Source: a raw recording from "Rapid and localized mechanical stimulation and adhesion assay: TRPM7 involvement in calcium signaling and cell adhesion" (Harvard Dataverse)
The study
The authors vibrate the soft gel beside single human umbilical vein endothelial cells (HUVECs) with a glass probe and image calcium. One series varies gel coating; the other compares siRNA against the ion channel TRPM7 with non-targeting siRNA.

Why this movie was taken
It is one of many single-field recordings collected to compare conditions, here TRPM7 siRNA (from the file name, delivered 2 days earlier) on fibronectin-coated 20 kPa polyacrylamide at 37 °C. It was not chosen as an example. Left: DIC. Right: same field, YPet/ECFP ratio of the Cameleon calcium sensor (higher = more calcium), log scale: blue ≤1.5, cyan 2.0, green 2.7, yellow 3.7, red ≥5. Brightness follows sensor fluorescence; colour in dim areas is unreliable. 40x widefield; pixel size about 0.4 µm (inferred). There are 32 unevenly spaced frames over 0-605 s: every 30 s to 120 s, then from 195 s every 5-10 s, and every 30 s again after 365 s. The stimulus (about 207 Hz, brief) falls in the unfilmed gap between frames 5 and 6 (120-195 s); vibration is not filmed and probe position is not logged. Fluorescence is smoothed and background-subtracted per frame, without bleach or drift correction.

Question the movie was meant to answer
Does the calcium ratio change after the stimulus, and if so where, when and for how long?

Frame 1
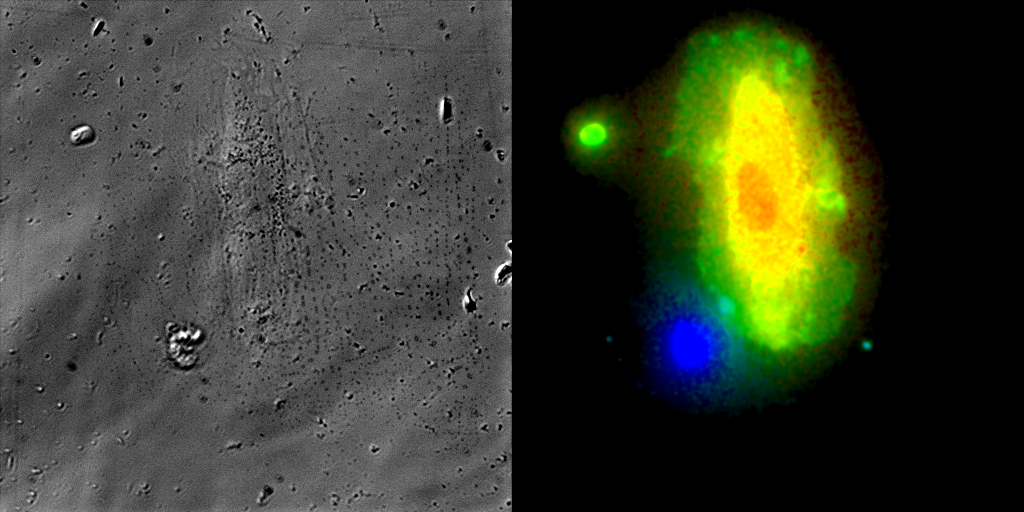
This is a single endothelial cell, spread and elongated on fibronectin, with integrin adhesions linking its actin cytoskeleton to the soft gel. DIC shows its granular, organelle-rich centre and faint lengthwise striations, probably stress fibres. Endothelial cells normally keep cytosolic calcium near 100 nM, with pumps exporting it or loading it into the ER. Force can raise it through membrane channels, ER release, or both. When Cameleon binds calcium, its ECFP transfers more energy to YPet and the ratio rises.

The experiment asks whether vibration carried through the gel raises calcium when TRPM7, a cation channel fused to a kinase and a candidate force-responsive entry route, has been targeted by siRNA. The frames cannot show how much channel remains in this cell.

Before stimulation the cell is intact and well spread. Its thick body reads roughly 3.6–3.9, an oval that is probably the nucleus slightly higher at about 4.1, and the thin margins about 3.1–3.4. This need not be a calcium gradient: background and autofluorescence weigh more where cytoplasm is thin, and the sensor may behave differently in the nucleus. The very low-ratio body beside one end matches a clumped, rounded object in DIC, probably cell debris fluorescing in the ECFP channel. One frame cannot establish whether this baseline is steady.

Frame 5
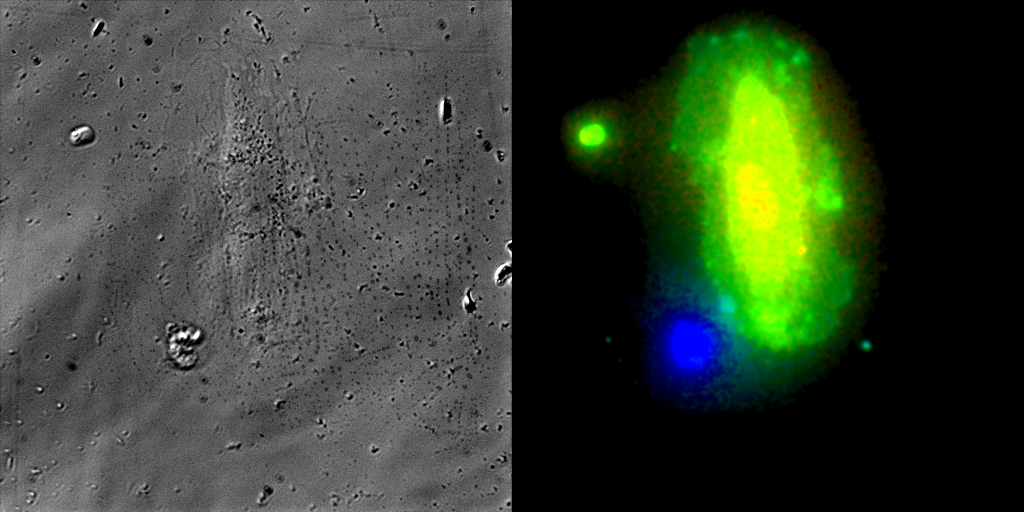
The cell's calcium reading is falling before any vibration. The label's 78 s is the fifth recorded frame, so by the recording schedule it is 120 s, the last view before the stimulus. Cameleon's ratio in the thick body drops from about 3.8 to 3.4, and the probable nucleus falls with it, from about 4.1 to 3.7. Little changes at first; most of the fall comes in the last two intervals, with no visible travelling front.

One reading is that calcium was slightly raised at the start, perhaps by handling, and that pumps are now clearing it, with the nucleus following through its pores. YPet bleaching could also lower the ratio everywhere, though steady bleaching would not by itself explain the late acceleration, and the sensor's brightness in the margins hardly changes. The separate fluorescent particle near the cell stays close to 3, which argues against a field-wide drift in the ratio.

The cell's edges hold their positions and it shows no retraction or rounding, so the baseline is drifting in an intact, stationary cell, and any response must be judged against that decline.

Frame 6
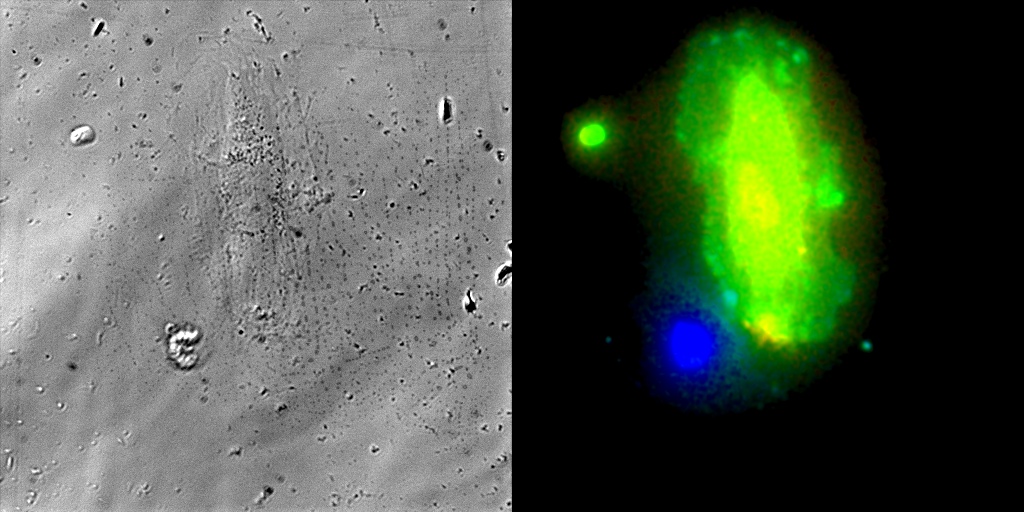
The cell answers at one end only in the first view after the stimulus (frame 6, 195 s by the schedule), with no cell-wide calcium rise. Cameleon at the tip beside the debris goes from about 3.0 to 3.4–3.7 in a small patch, while the thick body slips from about 3.4 to 3.3 and the probable nucleus from 3.7 to 3.5. A whole-cell transient could still have risen and been cleared in the unfilmed 75 s.

This tip is probably the stimulated end. Marks on the gel some 20–50 µm beyond it have shifted by about 2 µm since the last view, as if the probe had pressed there. In two non-targeting recordings of the series, calcium also rises first toward the same side of the field, but locally about twofold rather than by the fifth seen here. Entry through stretch-activated channels is the likeliest source: in this preparation, disabling ER release left mainly local responses near the probe (PMC3203865). What remaining TRPM7 contributes cannot be read here.

The same tip has begun to retract. Its edge, steady before the stimulus, has drawn in by about 2 µm and is ragged. Movement or debris background could exaggerate the ratio at that rim, less so in the patch's bright interior. The cell otherwise stays spread, which argues against gross injury.

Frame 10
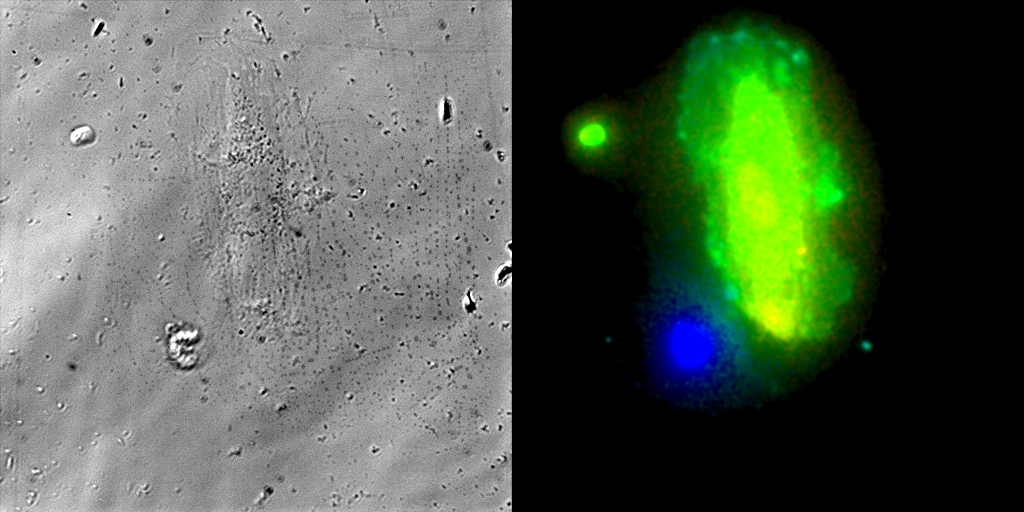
The cell's local calcium rise peaks and starts to fade without becoming a wave. By the recording schedule only 30 s pass here. Cameleon at the tip climbs from about 3.4 to 3.6, with spots near 3.9 at 215 s, then eases to about 3.5. The raised zone also creeps inward, reaching about 25 µm from the tip, and stops. Beyond it the far half of the body keeps falling, from about 3.2 to 3.0, and the probable nucleus from 3.5 to 3.35.

This rise and fade over several views makes a one-off shift between sensor exposures unlikely, though debris background could still contribute. Local entry is probably diffusing a short way inward before buffers and pumps absorb it, without the regenerative ER release that carries calcium through a whole cell.

The tip and the neighbouring flank go on retracting: the tip edge draws in another 2–4 µm, and the flank's margin brightens as its cytoplasm thickens. Calcium-calmodulin activates myosin light chain kinase, so the local rise could be driving contraction, but loosened adhesions giving way would look similar. TRPM7 loss could fit the failure to spread, since in mesenchymal stem cells TRPM7 siRNA reduced force-induced calcium entry and abolished ER-driven oscillations (PMC4337650), but one cell cannot show it.

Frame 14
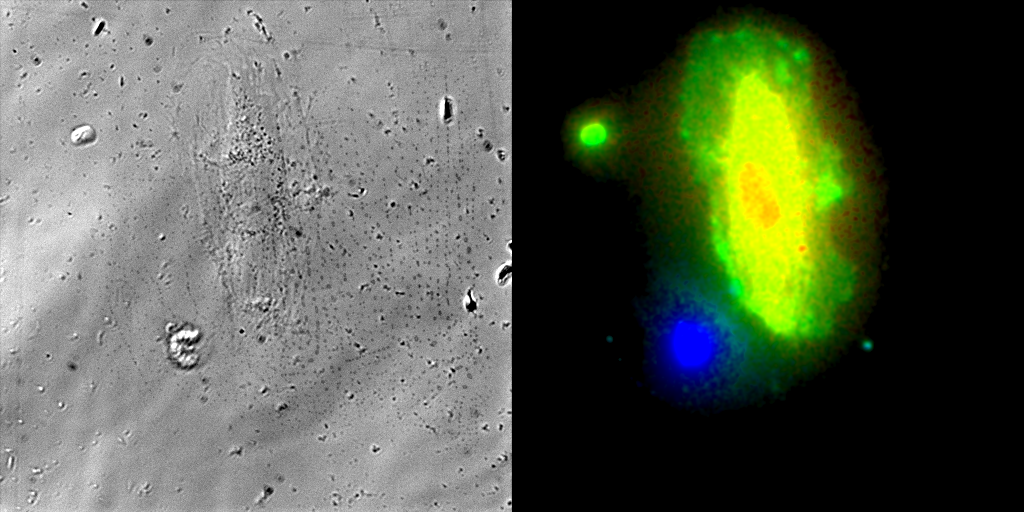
The cell now raises its calcium reading along its whole length together, without a visible front. By the recording schedule this takes 40 s: Cameleon in the thick body climbs from about 3.2 to 3.6 and in the probable nucleus from about 3.4 to 3.8. The thin margins rise too. The first step, between 225 and 235 s, appears in the body and nucleus within one 10 s interval and is among the largest; later steps shrink. The tip loses its separate high patch as this begins and drops to about 3.2, so it does not look like the origin of a travelling calcium wave.

Sustained entry or diffuse ER release is probably outpacing the pumps, with calcium reaching the nucleus through its pores. The separate fluorescent particle beside the cell barely changes, which argues against a field-wide ratio drift. This recovery also makes bleaching a poor sole explanation for the earlier fall.

The rise starts at least 30 s after the first post-stimulus view and only approaches the starting level, so it could be a delayed response or slow spontaneous fluctuation. In another TRPM7-siRNA recording of the series a local rise took about a minute to fill the cell, though there it visibly spread. The debris-side tip and flank meanwhile draw in by a further 1–3 µm.

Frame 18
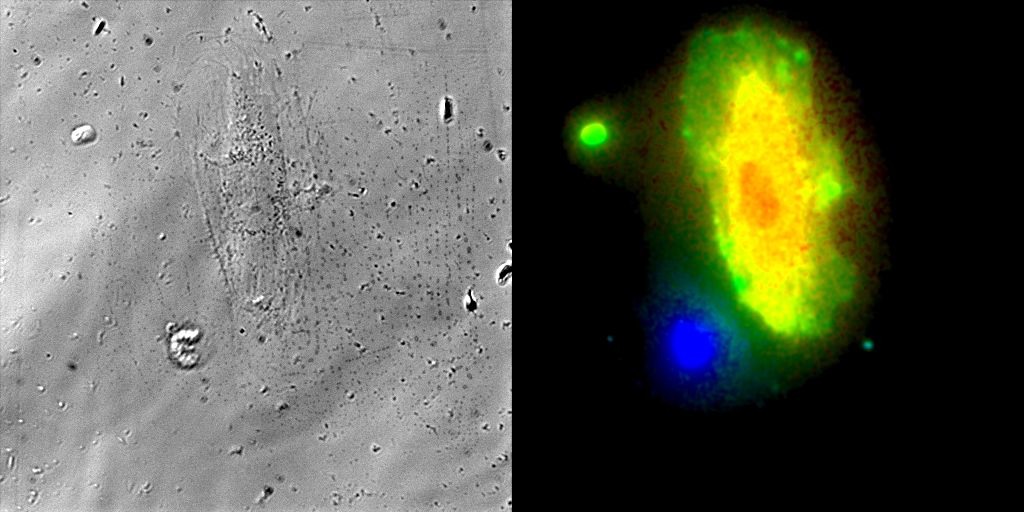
The cell keeps accumulating calcium along its length, and the rise now matches its pre-stimulus starting level. Over another 40 s by the recording schedule, Cameleon climbs in small steps from about 3.6 to 3.9 in the thick body and from about 3.8 to 4.1 in the probable nucleus. The tip beside the debris lags, from about 3.2 to 3.4, further evidence that it is not feeding the rise.

A slow ramp without a front suggests that entry or leak still modestly exceeds pumping, rather than a regenerative burst of ER release. The nearby fluorescent particle stays almost constant, so a field-wide drift is unlikely, though it may not carry sensor and cannot exclude ECFP bleaching.

In DIC, the debris-side flank shows a sharper lengthwise line, and the sensor-filled margin there has become a narrow, smooth edge that draws in by about 1 µm. This is probably the retracting border pulled taut, perhaps along a peripheral actin bundle. Calcium-calmodulin activates myosin in endothelial cells, so the global rise could sustain the pull, but withdrawal was already under way before that rise began. A link to vibration remains unproven, given the delay and drifting baseline.

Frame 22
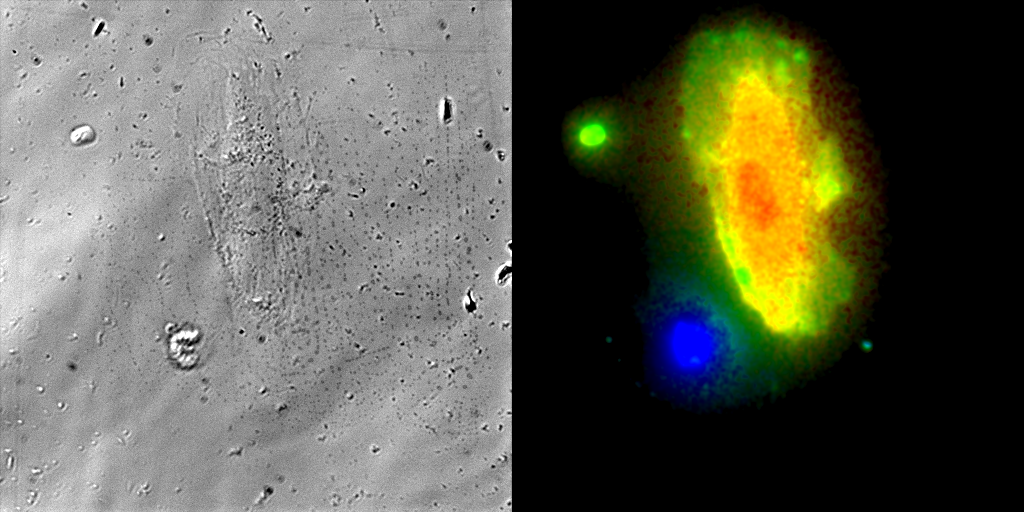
The cell is still slowly gaining calcium, about 150 s after the unfilmed stimulus gap, but the climb is shallower than when it began. Over another 40 s by the recording schedule, Cameleon in the thick body edges from about 3.9 to 4.0, and in the probable nucleus from about 4.1 to 4.3. Most of the body's gain comes early. The tip beside the debris, which had lagged, rises toward 3.7, so the whole length shares the increase without a front or oscillation.

Entry or leak probably now only slightly exceeds pump clearance, as calcium-activated membrane and ER pumps work harder and the cell approaches a new balance. The separate fluorescent particle only scatters around 3, so the gain belongs to the cell.

The debris-side flank keeps drawing in, by about another micrometre, and its border remains a taut line in DIC, while the tip itself has nearly paused. Withdrawal is therefore slow while calcium is high, and was fastest around the early local rise, which argues against global calcium as its main driver. The delayed, gradual course still does not establish a vibration response.

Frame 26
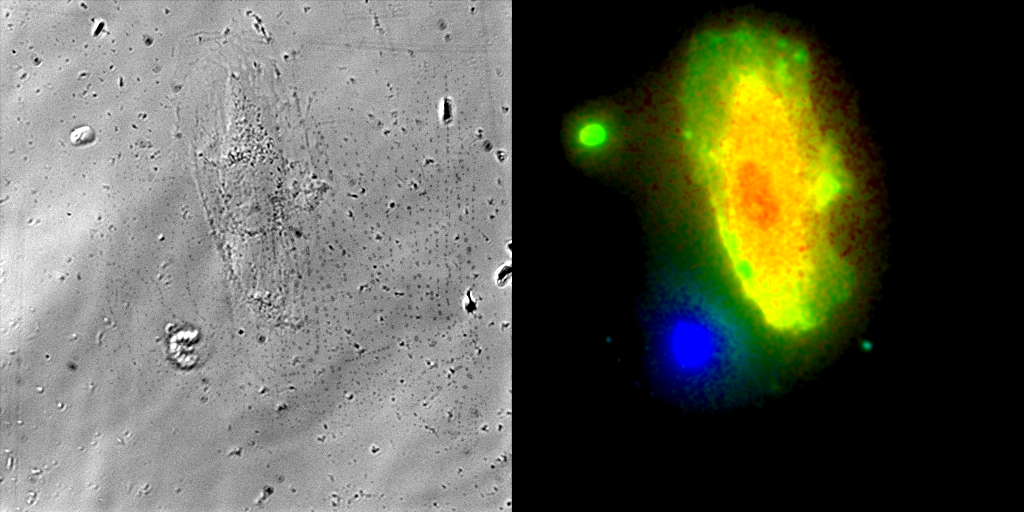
The cell has stopped accumulating calcium and may be starting to clear it. By the recording schedule this interval lasts 80 s, because views are again 30 s apart after 365 s. Cameleon in the thick body holds near 4.05 through most of it, with the probable nucleus near 4.3. In the last view both ease together, to roughly 3.95 and 4.2, and the tip beside the debris also softens, without a moving boundary.

A plateau fits entry or leak being matched by the membrane and ER pumps. The small fall would follow if entry wanes or export catches up, with nuclear calcium leaving through the pores. The decline is one step, so it needs confirming, but the separate particle does not share it.

The debris-side tip and flank draw in by another 1–2 µm, so retraction continues through the plateau while the opposite end keeps its place. A slow hump, after a baseline that was already moving, still fits spontaneous fluctuation as well as a delayed vibration response.

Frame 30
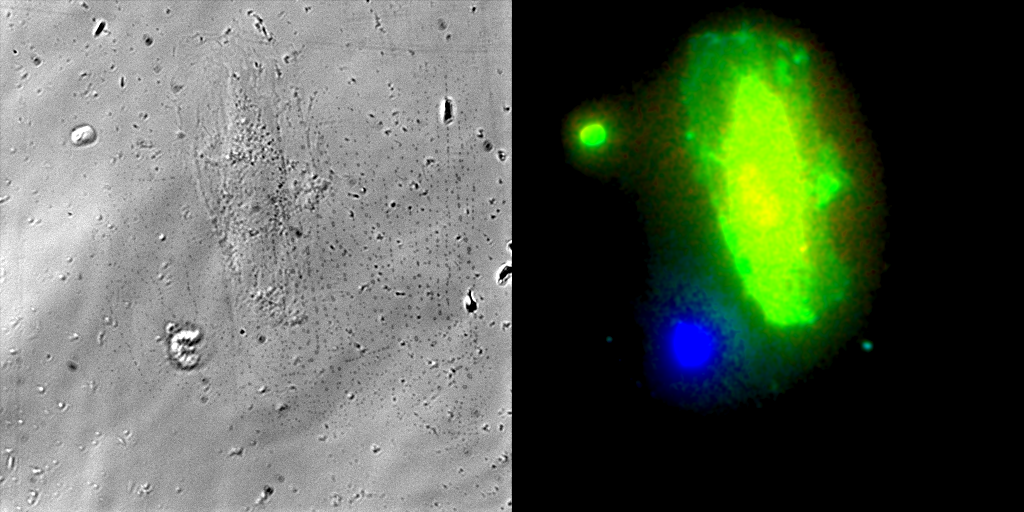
The cell is now clearing its calcium load, confirming that the small fall seen last time was the start of a real decline. By the recording schedule this interval covers 120 s. Cameleon in the thick body drops from about 3.95 to 3.3 and in the probable nucleus from about 4.2 to 3.5, close to their levels in the last view before stimulation. The margins and the tip beside the debris fall too, with no moving boundary.

The fall starts slowly and steepens, from about 0.1 to 0.2 per 30 s in the body. Pumps working against constant entry would clear fastest at first, so entry or leak is probably being withdrawn progressively, or calmodulin-activated membrane pumps are gaining strength. The separate particle hardly changes, so field-wide drift explains little. DIC texture softens late, after the decline is well under way.

The debris-side tip creeps in by about another micrometre and the cell otherwise stays spread, so retraction does not reverse as calcium falls. The pre-stimulus fall had a similar accelerating shape, which keeps slow spontaneous fluctuation plausible, though a delayed, reversible vibration response remains possible.

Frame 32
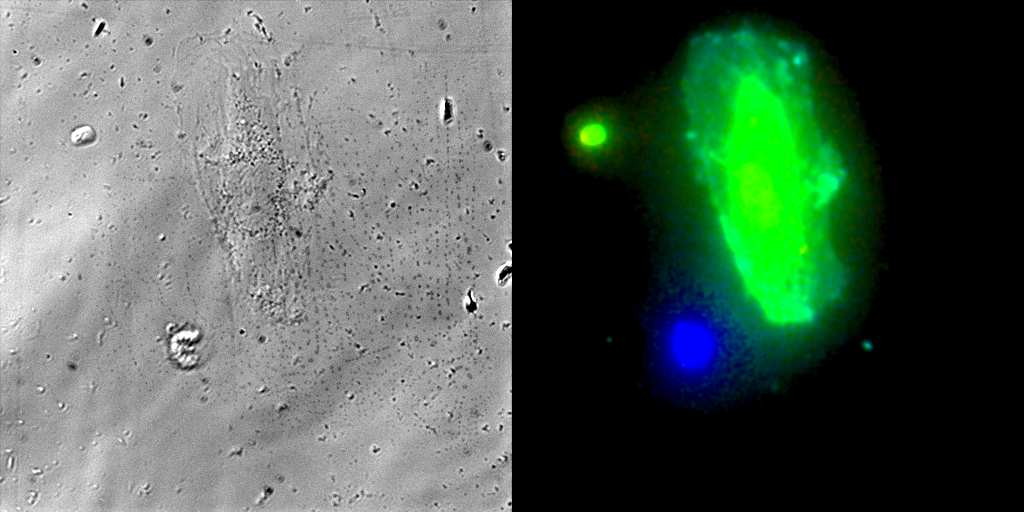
The cell keeps clearing calcium and ends the recording below its pre-stimulus reading. Over 60 s by the recording schedule, Cameleon in the thick body falls by about 0.2, then by 0.4, from about 3.3 to 2.7, and the probable nucleus goes from about 3.5 to 2.9. The margins and the tip beside the debris fall too, without a front.

Export probably still exceeds entry: calmodulin-activated membrane pumps may stay active after calcium falls, and waning entry would add to this. The separate particle holds or rises slightly, which argues against field-wide drift. DIC and the cell's margins sharpen in the last view, however, so refocusing may exaggerate that step. The sensor has dimmed by less than a tenth over the recording, so bleaching probably adds only modestly.

The debris-side tip and flank end some 8–13 µm inside their starting outline. The movie therefore shows a small early calcium rise at one end, lasting retraction of that end, and a delayed, reversible, cell-wide rise on an unstable baseline. The early rise fits the probable probe site; the later one cannot be assigned to vibration, nor any part to TRPM7 loss, from this cell.

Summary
This endothelial cell sets its cytosolic calcium by balancing entry and ER release against pumps; Cameleon reports that balance. Times here follow the recording schedule, not the frame labels.

Between 0 and 120 s, before stimulation, the thick body fell from about 3.8 to 3.4 while the cell's outline stayed put. At 195 s, the first view after the stimulus gap, the body was near 3.3 and still falling, but the tip beside the debris had risen from about 3.0 to 3.4. It peaked near 3.6 at 215 s, spread about 25 µm inward and faded by 235 s. From 225–235 s the ratio rose along the rest of the cell together, without a front, reaching about 4.0 by 345 s and holding to nearly 400 s. It then fell to about 3.3 by 545 s and 2.7 by 605 s. The probable nucleus followed throughout.

The debris-side tip began to retract during the stimulus gap and, with its flank, ended 8–13 µm inside its starting outline. A slow excess of entry or leak over export, later reversed, fits the global rise better than a regenerative ER burst.

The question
Partly answered. The ratio changes after the stimulus in two ways: a small tip patch at 195 s (label 98 s) that peaks at 215 s and is gone by about 235 s, then a cell-wide rise that stays above the last pre-stimulus level for about four and a half minutes (of the frames shown, 332 and 488 s show it high and 605 s shows it reversed). The tip is probably the stimulated end, because gel marks just beyond it shifted during the gap. The global rise starts 30–40 s after imaging resumed; an immediate transient could have been missed.

The early patch is small: averaged over the nearest third of the cell it stays within the 10% that this group has treated as no response (PMC3203865). The global rise is about 18% over the last pre-stimulus view but only 5% over the first, so the moving baseline prevents assigning it to vibration. Two non-targeting recordings of the series rise immediately and about twofold near the same side of the field. Three other TRPM7-siRNA recordings show a slow, spreading rise, a steady drift and almost nothing. That pattern suggests weaker responses after TRPM7 siRNA, but so few cells, recorded months apart, cannot show it.

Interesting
1. The cell retracts only at the end that probably faced the probe. Withdrawal is fastest at 195–225 s, with the local calcium rise, and slow at the global peak. Local calcium may drive myosin there, or vibration may have loosened adhesions. Retraction is highly certain; its cause is not. Traction microscopy with and without a myosin inhibitor or calcium chelator would test it.

2. The local rise fails to trigger an immediate global one. In this preparation, disabling ER release also left mainly local responses (PMC3203865), and in mesenchymal stem cells TRPM7 siRNA weakened both force-induced entry and ER release (PMC4337650). Weak entry here may not have reached the threshold for ER release. Confidence is moderate that the patch is calcium and low on the mechanism. Matched controls, an ER calcium sensor and a calcium-insensitive control sensor would separate these.

3. The whole cell falls, rises and falls again over minutes. This may be slow spontaneous fluctuation, perhaps from varying store-operated entry, or a late response. The humped course is fairly certain, its origin not. Long unstimulated recordings, then calcium-free medium or an Orai blocker, would test this; an ionomycin/EGTA calibration would check the final undershoot.

